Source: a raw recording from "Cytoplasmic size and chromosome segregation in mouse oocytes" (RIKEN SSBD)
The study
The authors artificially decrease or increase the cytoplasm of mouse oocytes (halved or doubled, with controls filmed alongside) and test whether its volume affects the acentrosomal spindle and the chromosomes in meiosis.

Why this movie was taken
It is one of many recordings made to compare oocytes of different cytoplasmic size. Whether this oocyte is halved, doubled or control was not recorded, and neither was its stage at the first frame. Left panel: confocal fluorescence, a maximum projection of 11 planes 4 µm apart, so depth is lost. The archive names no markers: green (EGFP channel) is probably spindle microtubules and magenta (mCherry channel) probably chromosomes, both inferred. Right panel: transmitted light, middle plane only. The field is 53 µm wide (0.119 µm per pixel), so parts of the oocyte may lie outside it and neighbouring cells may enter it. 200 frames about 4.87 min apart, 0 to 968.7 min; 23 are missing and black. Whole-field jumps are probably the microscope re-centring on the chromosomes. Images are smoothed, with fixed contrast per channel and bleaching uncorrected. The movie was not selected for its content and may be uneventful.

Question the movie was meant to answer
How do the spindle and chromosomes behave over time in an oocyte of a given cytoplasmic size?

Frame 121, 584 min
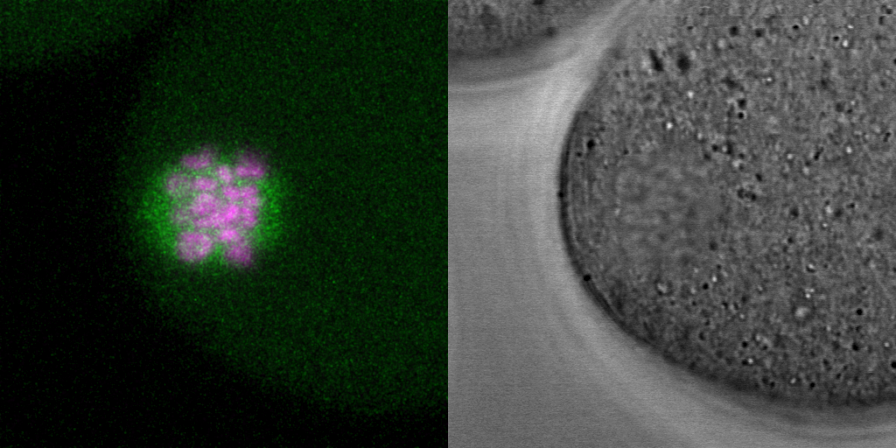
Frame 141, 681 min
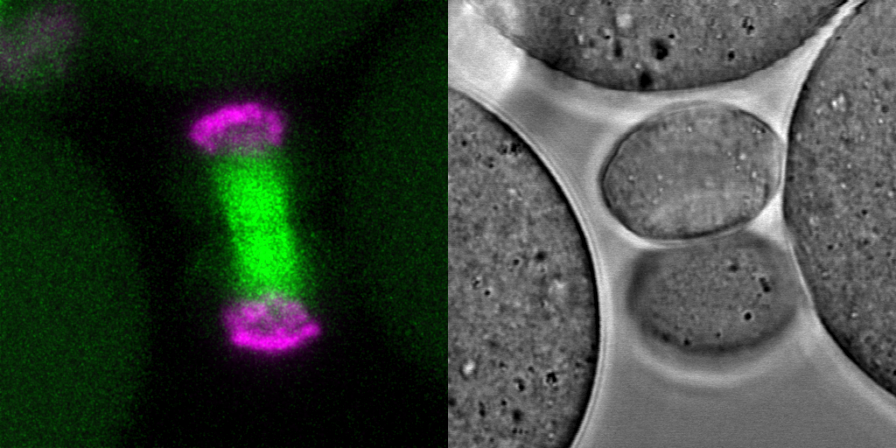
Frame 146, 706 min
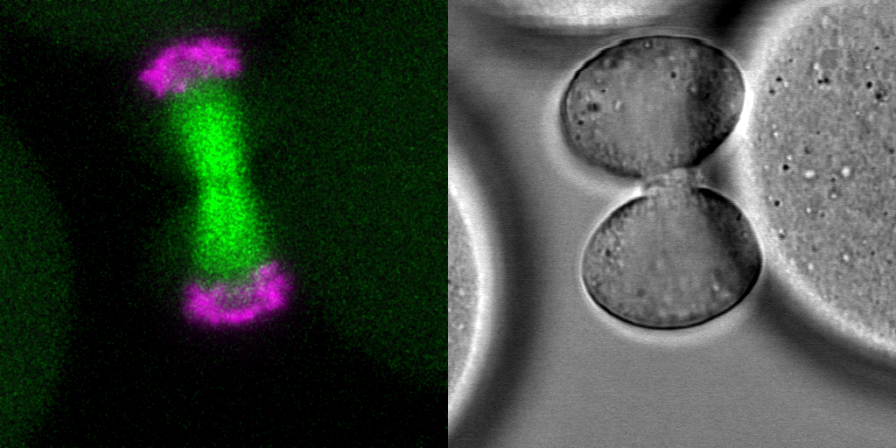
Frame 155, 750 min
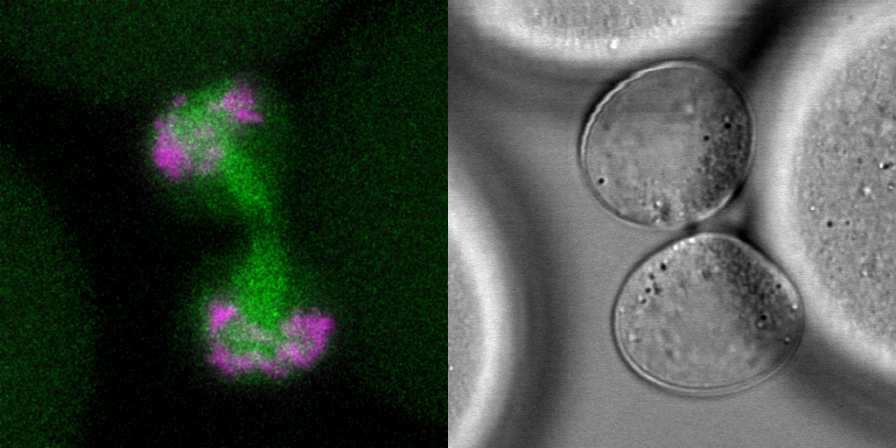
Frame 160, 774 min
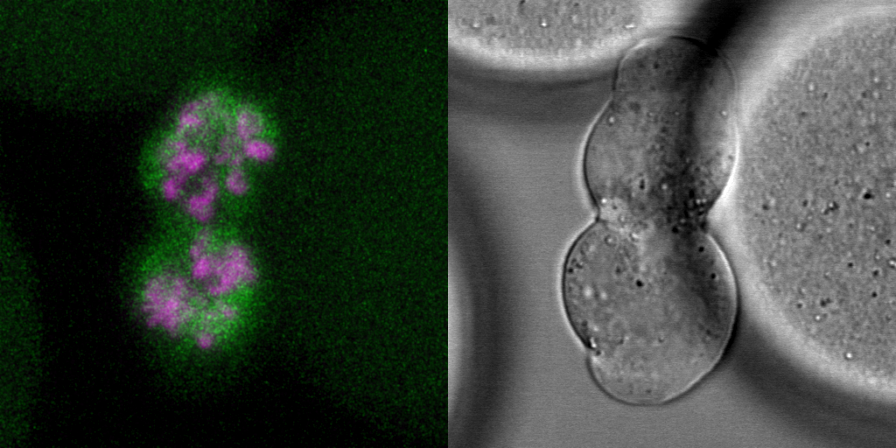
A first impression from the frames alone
The oocyte expels the whole anaphase I spindle with both chromosome sets. Seen: the spindle lies inside the oocyte until about 623 min. From 628-633 min both chromosome groups and the presumed spindle lie in a small two-lobed body, and the visible part of the large oocyte holds no chromosomes. Known: polar body extrusion normally keeps one set in the oocyte. Inference: positioning of the spindle relative to the cortex failed at anaphase, so the oocyte probably emptied itself of chromosomes. Manipulated cytoplasm, culture or light damage could contribute. The background does not mention this outcome.

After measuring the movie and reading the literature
One egg cell expels both chromosome sets
In one of three filmed mouse egg cells whose first division could be judged, both chromosome sets and the spindle between them left the large cell in one small two-lobed body, and no chromosomes could be seen in the part of the large cell still in view.

What is untested comes first: no actin signal, no z-stack, no record of this oocyte's class, and part of the oocyte out of view. The cause therefore stays open. The event itself is well supported, in 1 of 3 oocytes whose first division could be judged.

A mouse oocyte normally keeps one chromosome set at meiosis I. Here the chromosomes lie about 11-14 um inside the outline until frame 129; one interval later (about 4.9 min) they lie over a two-lobed bleb at the edge. In frames 136-139 both sets, measured separately, are 9-13 um outside, with every chromosome pixel beyond the oocyte outline. In the control L14 the same measure puts one set outside and the other 14 um inside (frame 122). The frames around the exit are present and show the same oocyte and neighbour. Total magenta does not halve, although it varies by about 25%, and no chromosome-like focus is left in the visible oocyte. A ring measure of surrounding cytoplasm mostly agrees, but is raised in several frames (up to 0.67) where neighbours enter the ring, and does not discriminate in L42. A projection could not place both sets beyond the outline, but could conceal stray chromosomes or tilt.

The spindle goes on working outside: it elongates and a furrow splits the body into two near-equal lobes, which fuse again from about 774 min.

Why did neither set stay? In L14 at early anaphase two bulges flank a spindle still inside; then it turns and one set is drawn in. The same sequence is described for meiosis II (PMC8448345). The present oocyte also shows two lobes at first sight, so a failure to resolve this stage is a plausible inference. One measurement speaks against the simplest version: before anaphase this spindle was oblique, about 57-64 degrees from the inward direction, while L14's was more parallel, 76-88, yet divided normally. Blocked rotation in meiosis II also mostly prevented polar bodies instead of expelling both sets. I put this mechanism at 0.4 and a locally weak cortex at 0.35.

The nearest paper opened, PMC7162913, empties meiosis II oocytes with nocodazole, chromosomes unsegregated. What remains new is a case in meiosis I, without a recorded spindle drug, with segregating sets on a working spindle. The source paper could not be read beyond its abstract. With one event and none in two other anaphases, no frequency and no link to cytoplasmic size follows. Next: original stacks of frames 128-140, and a count of both-set extrusions by oocyte class.

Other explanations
1. Local cortical weakness (micromanipulation, apparent absence of a zona, light, contact with neighbours): the cortex herniates and carries the spindle out. Not testable here; L42 touches a neighbour and divides normally. About 0.35.
2. Other or mixed causes, including abnormal cytoplasmic size (class not recorded). About 0.2.
3. Stage moved to another cell: frames 128-132 share oocyte, neighbour and chromosome mass. About 0.02.
4. Projection overlap hiding a set inside the oocyte: both sets wholly beyond the outline in frames 136-139, and both lobes come into focus as cells. About 0.02.
5. Normal polar body that then divides: no retained set is seen and total magenta does not halve. About 0.02.
A second magenta-green body at the upper left (frames 134-143) may be a neighbour's polar body or a second such event; unresolved and not counted.

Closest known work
Nearest: PMC7162913 (passages read): low nocodazole, including accidental drift between drops, sends all oocyte chromosomes into the second polar body. Same: an oocyte emptied through a polar body. Left as new: meiosis I, no recorded spindle drug, both segregating sets with a working spindle, and cleavage of the expelled body.
PMC8448345 (passages read): anaphase II, two protrusions, rotation, collapse of one; PLK1 inhibition blocks rotation and polar bodies mostly fail (3/105). No both-set extrusion in the passages read; its result goes against blocked rotation alone giving expulsion.
PMC6168559 (passages read): F-actin drives spindle and protrusion after anaphase I onset, at the leading pole.
PMC3179692 (passages read): protrusion and invagination rotate the meiosis II spindle.
PMC3690527 (passages read): N-WASP over both sets in anaphase II, later only over the polar body.
PMC3953396 (not opened; search summary): demecolcine protrusions with all chromosomes, porcine.

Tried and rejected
A parallel spindle as the distinguishing cause was my earlier reading; a check did not support it (main 57-64 degrees just before, L14 76-88). A check's in-plane angles for main (53, 34 and 15 degrees at 128-130; 1-19 at 115-122) also go against it, though neighbours' green and tilt affect them. A check's tilt assumes a 20.2 um spindle of rotational symmetry.
Circle fits with residual above 8 px (main 131-134 in a check, main after 139 in a check, most of late L14) are not used as evidence. Oocyte radius is too variable to class the oocyte. 
Projection, display and excerpting: the left panel is a maximum projection, so overlap could mimic 'inside' but not place both sets entirely beyond the outline; it could hide a tilt and weakens intensity sums. Red saturation is 0-35 pixels; green saturates at 139 (1039 pixels). Black frames 126, 127 and 133 do not cover the exit. Cropping could hide chromosomes in the unseen oocyte.

